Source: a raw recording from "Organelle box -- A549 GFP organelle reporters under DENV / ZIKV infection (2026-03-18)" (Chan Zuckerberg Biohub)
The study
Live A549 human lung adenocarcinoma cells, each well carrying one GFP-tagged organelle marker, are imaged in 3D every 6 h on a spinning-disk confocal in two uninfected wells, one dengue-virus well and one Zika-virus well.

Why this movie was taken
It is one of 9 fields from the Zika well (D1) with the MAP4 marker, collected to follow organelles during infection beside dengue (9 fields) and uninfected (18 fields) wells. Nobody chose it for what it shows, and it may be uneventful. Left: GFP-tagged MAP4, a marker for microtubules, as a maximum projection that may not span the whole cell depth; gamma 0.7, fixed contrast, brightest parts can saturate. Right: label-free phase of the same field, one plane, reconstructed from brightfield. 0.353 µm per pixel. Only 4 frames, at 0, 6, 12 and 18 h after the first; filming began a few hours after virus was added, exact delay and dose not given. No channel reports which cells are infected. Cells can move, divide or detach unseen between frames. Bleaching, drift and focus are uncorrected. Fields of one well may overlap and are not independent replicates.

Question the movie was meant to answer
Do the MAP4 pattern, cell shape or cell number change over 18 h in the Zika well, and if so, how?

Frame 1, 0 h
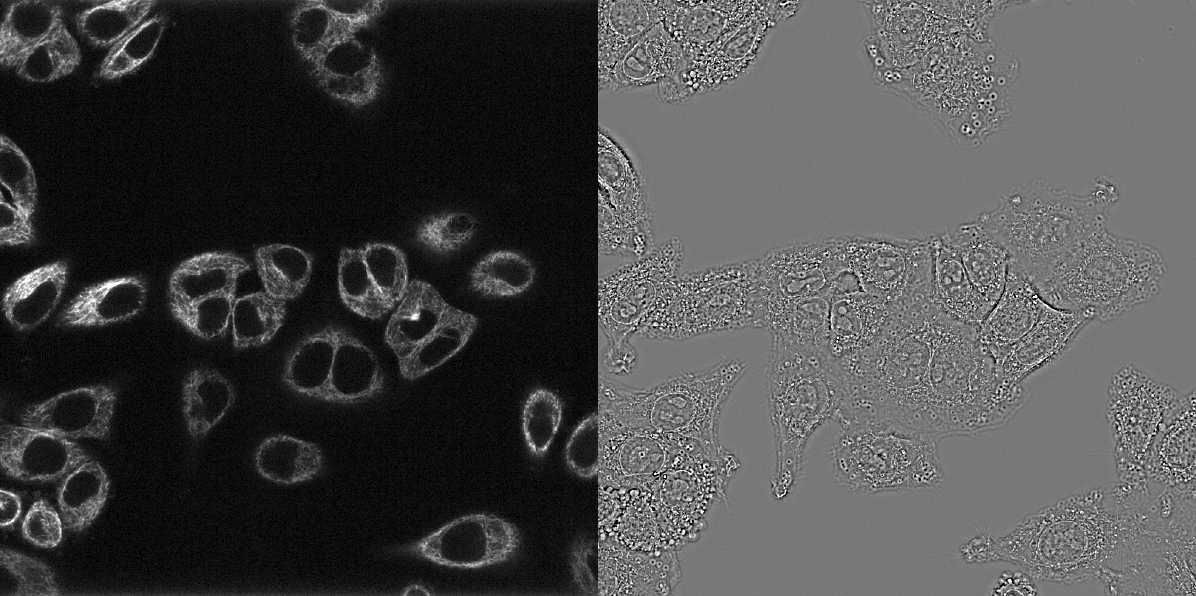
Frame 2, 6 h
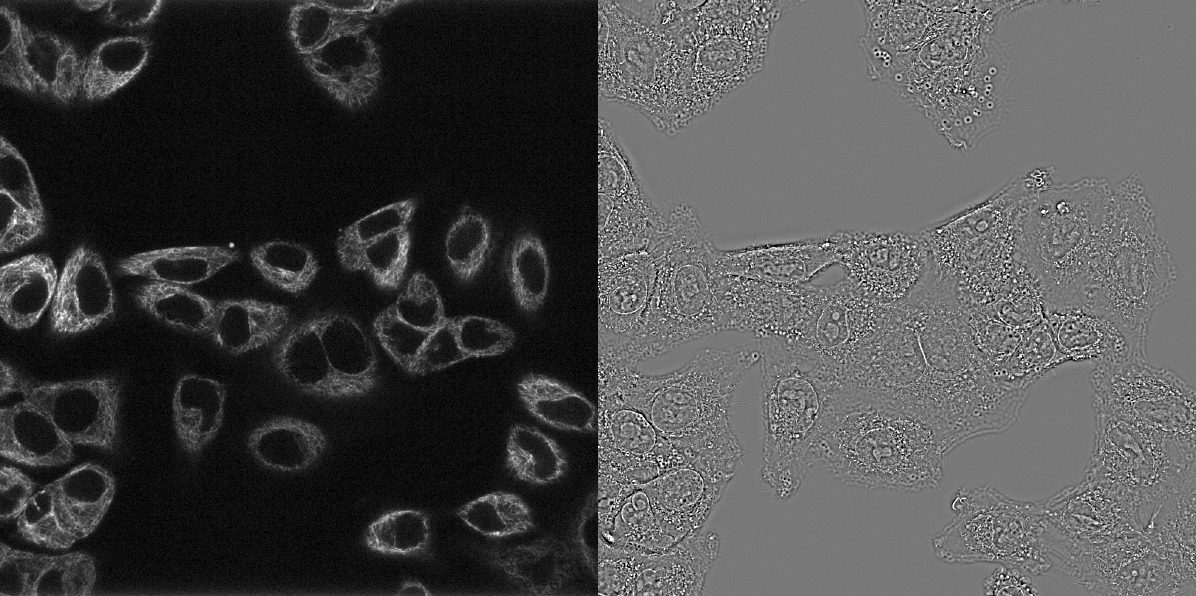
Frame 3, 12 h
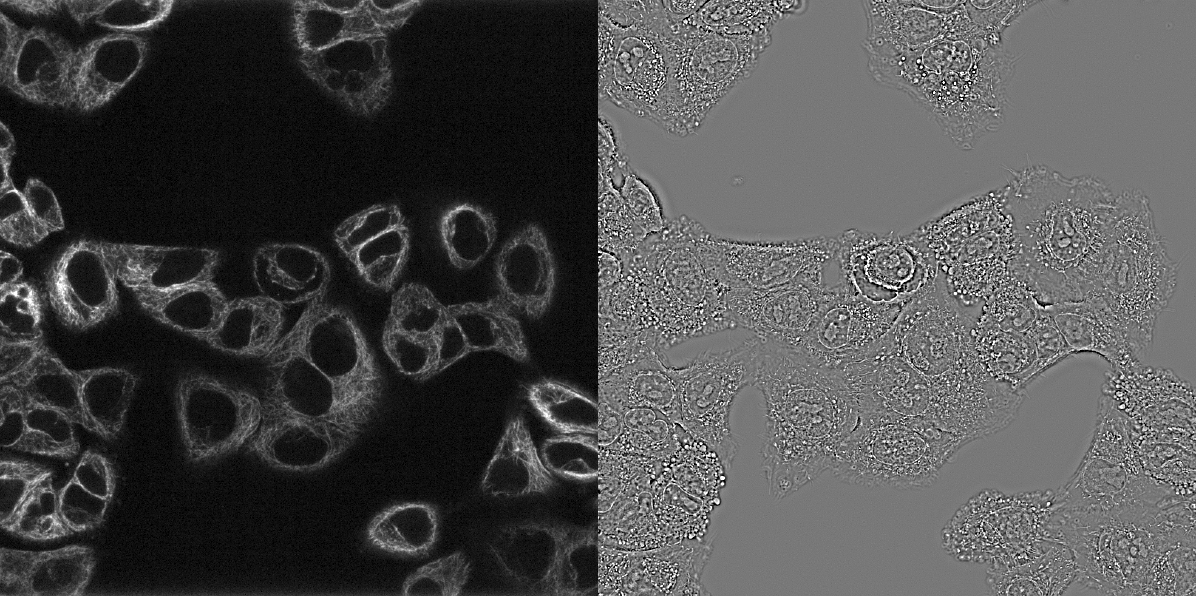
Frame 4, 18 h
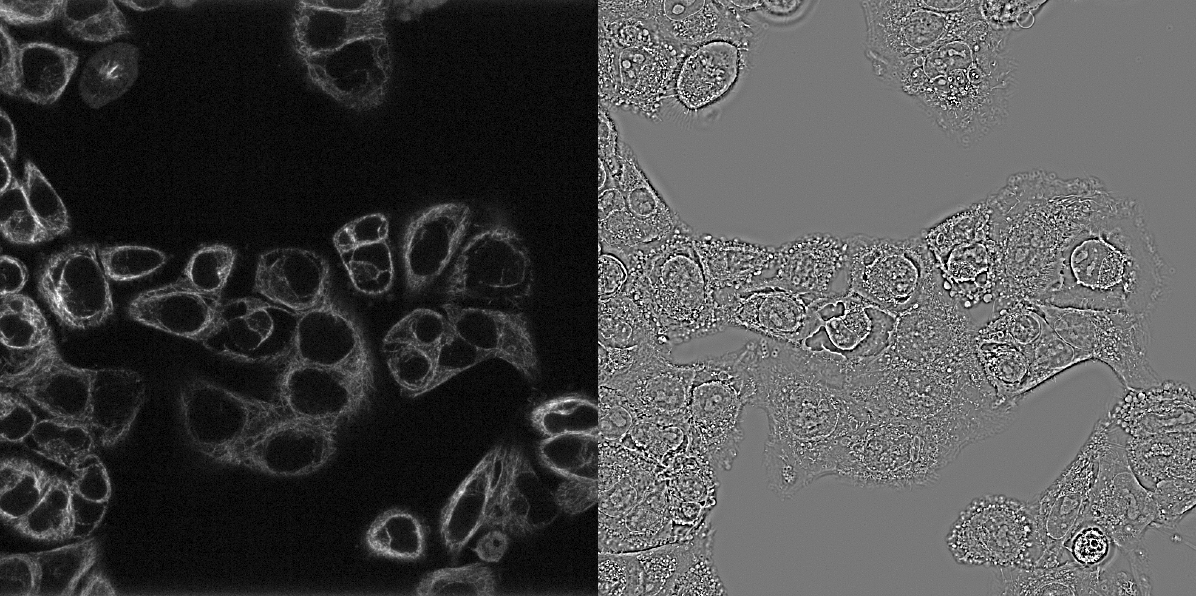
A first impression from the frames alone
MAP4 splits into an inner perinuclear shell and an outer rim, with smooth MAP4-free space between them. Seen: at 12 h one cell has a mesh hugging its nucleus, a thin outer rim and a MAP4-free crescent between, with matching concentric phase boundaries. At 18 h the neighbour, which had an ordinary one-sided mesh at 12 h, shows an inner shell beside a larger void. The notes report the pattern in two other Zika-well fields but no comparable set in two uninfected fields and one dengue field. Known: Zika remodels ER, gathers microtubules around the nucleus and can cause ER-derived vacuolation in other cells. Inference: giant vacuoles displace the network while a perinuclear microtubule body survives. Such large, discrete compartments are not explained by the background and could be a Zika-specific state distinct from the usual cage.

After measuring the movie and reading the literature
Clear spaces split nucleus from outer microtubules
In two separate fields of one Zika-virus well, a few cells (five clear, two weaker) developed large clear spaces between the nucleus with its nearby microtubules and an outer microtubule rim, which was not seen in one dengue and two uninfected fields; what the spaces are and whether the virus causes them was not tested.

What was not tested comes first. These files have no ER marker, infection marker, nuclear stain or z-stack, and there is only one Zika well. They can show a shape and when it appears, but not its membrane, its closure in 3D or its cause.

The shape is real. At 12 h the upper-edge cell has a microtubule mesh against its nucleus, a gap about 4 µm wide and an outer rim. MAP4 in the gap is near background, and phase shows matching sharp borders. Its neighbour is ordinary at 0, 6 and 12 h; at 18 h its nucleus and granular zone form a compact core with clear lobes around it and a thin outer band. In all I count five clear cells in two separate fields, two in this one and three in ZIKV_6, plus two weaker cells here. Each field holds about 45 cells by a rough count, so most cells lack it. I withdrew one cell that I had counted before. None is seen at 0 or 6 h.

ZIKV_7 is not a third field: it contains the same cells. Two uninfected fields and one dengue field show none at any time. This fits a link with Zika, but one well cannot separate virus from well, and the dengue well's infection level is unknown.

Could the processing make it? A maximum projection can nest cells lying at different heights, or miss a layer. The single-plane phase image shows the same borders, which argues against this, but only the z-stacks can settle it. The spaces are not gaps to bare substrate: their phase texture is about ten times that of a cell-free hole beside the edge cell. The same texture also means they are not shown to be empty fluid.

The best reading is giant vacuoles inside the cell, about 78% likely. ER-derived and Zika-driven is about 50%, resting on print: ER-derived vacuoles in Zika infection and microtubule cages round replication sites and nucleus in A549. Other vacuoles, a cell inside a cell, or stacked layers remain open. Several results cut against a tidy story: the edge cell's large space mostly disappears by 18 h, one weaker cell's space is not MAP4-free on one side, and MAP4 holes alone can be nuclear lobes.

There is no source paper. Vacuoles and cages are each known; only their combination in one cell was not found in what I opened, and the main vacuolation paper was unavailable. The existing z-stacks and other organelle wells would be the first test.

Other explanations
1) Vacuoles of macropinosome or endolysosome origin, or ER swelling from stress unrelated to virus, in this one well: about 28%. Would look the same here; not excluded. A paper listed in a check (abstract only) attributes drug-induced vacuolation of A549 to macropinosomes. 2) Cell-in-cell, or a neighbour wrapping a shrunken cell: about 10%. For: a compact core with its own sharp border. Against: no second nucleus seen by eye in the outer band, and the neighbour's nucleus and granular pocket sat in one spread cell at 12 h. No nuclear stain, 6 h gaps; not excluded. 3) Cells or layers at different heights nested by the projection, or the sampled slab missing a layer: about 10%. Against: the single-plane phase shows the same borders, and bare extracellular holes look different (sd 2.7-2.9). Not excluded without z. 4) Pure display or drift artefact: about 2%.

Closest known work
Nearest that I opened: PMC6971992 (review, passages): says time-lapse and electron microscopy showed extensive ER-derived vacuoles in Zika-infected cells, ending in paraptosis-like death (citing Monel 2017). Same: large cytoplasmic vacuoles under Zika. Differs: passages read do not describe microtubules or a core cut off from the cortex. PMC13288479 (opened, passages): in A549, Zika and West Nile replication vesicles cluster on one side of the nucleus, with a microtubule cage round them and the nucleus. Same: cell line and inner shell; differs: no vacuole or outer rim in the passages found. What is left as new is only the combination: both features in the same cell, with the clear space between inner and outer MAP4. PMC5470047 (Monel 2017): tried, not available, so it could already show this. PMC9555206 (opened, passages): cites that work for HeLa, fibroblasts and astrocytes; 217 of 247 Zika-infected neural progenitors had vacuoles. PMC7508361 (opened, passages): Zika vacuolation in myoblasts. PMC10264389 (opened, passages): drug-induced ER stress widens the nuclear envelope space up to 120 nm, far below micrometres. PMC11496782 (opened): label-free Japanese encephalitis virus imaging; convoluted membranes, no clear moats in the parts read. PMC5340982: tried, not available.

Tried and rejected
Phase-edge pixel count: main 2373, 1578, 3371, 9540 and ZIKV_6 1611, 4024, 3390, 5696; DENV_8 3169, 2976, 2964, 2807; uninfected fields 826-2719 across times. It picks up mitotic and dead cells and borders, and at 12 h it barely separates Zika (3371, 3390) from dengue (2964), so it only nominated tiles. Shuffled tiles: 8 of 36 Zika tiles first scored positive, 0 of 47 comparison tiles; after enlargement 5 are clear, 2 weaker, 1 withdrawn. Blinding was weak because I had seen the fields; tiles are not independent, so no p value. Tiles left out a 35 px border; I checked six selected comparison crops including border areas and found no example, but one dengue crop has MAP4-dark holes beside a mesh that phase shows to be nuclear lobes: MAP4 holes alone are not diagnostic. Borderline tiles 44, 66 and 80, all ZIKV_6, were not counted. ZIKV_7 rejected as a replicate. Nuclear-envelope swelling alone rejected as main reading, because granular cytoplasm stays beside the nucleus in the core. Usual viral cage alone does not explain the clear spaces.

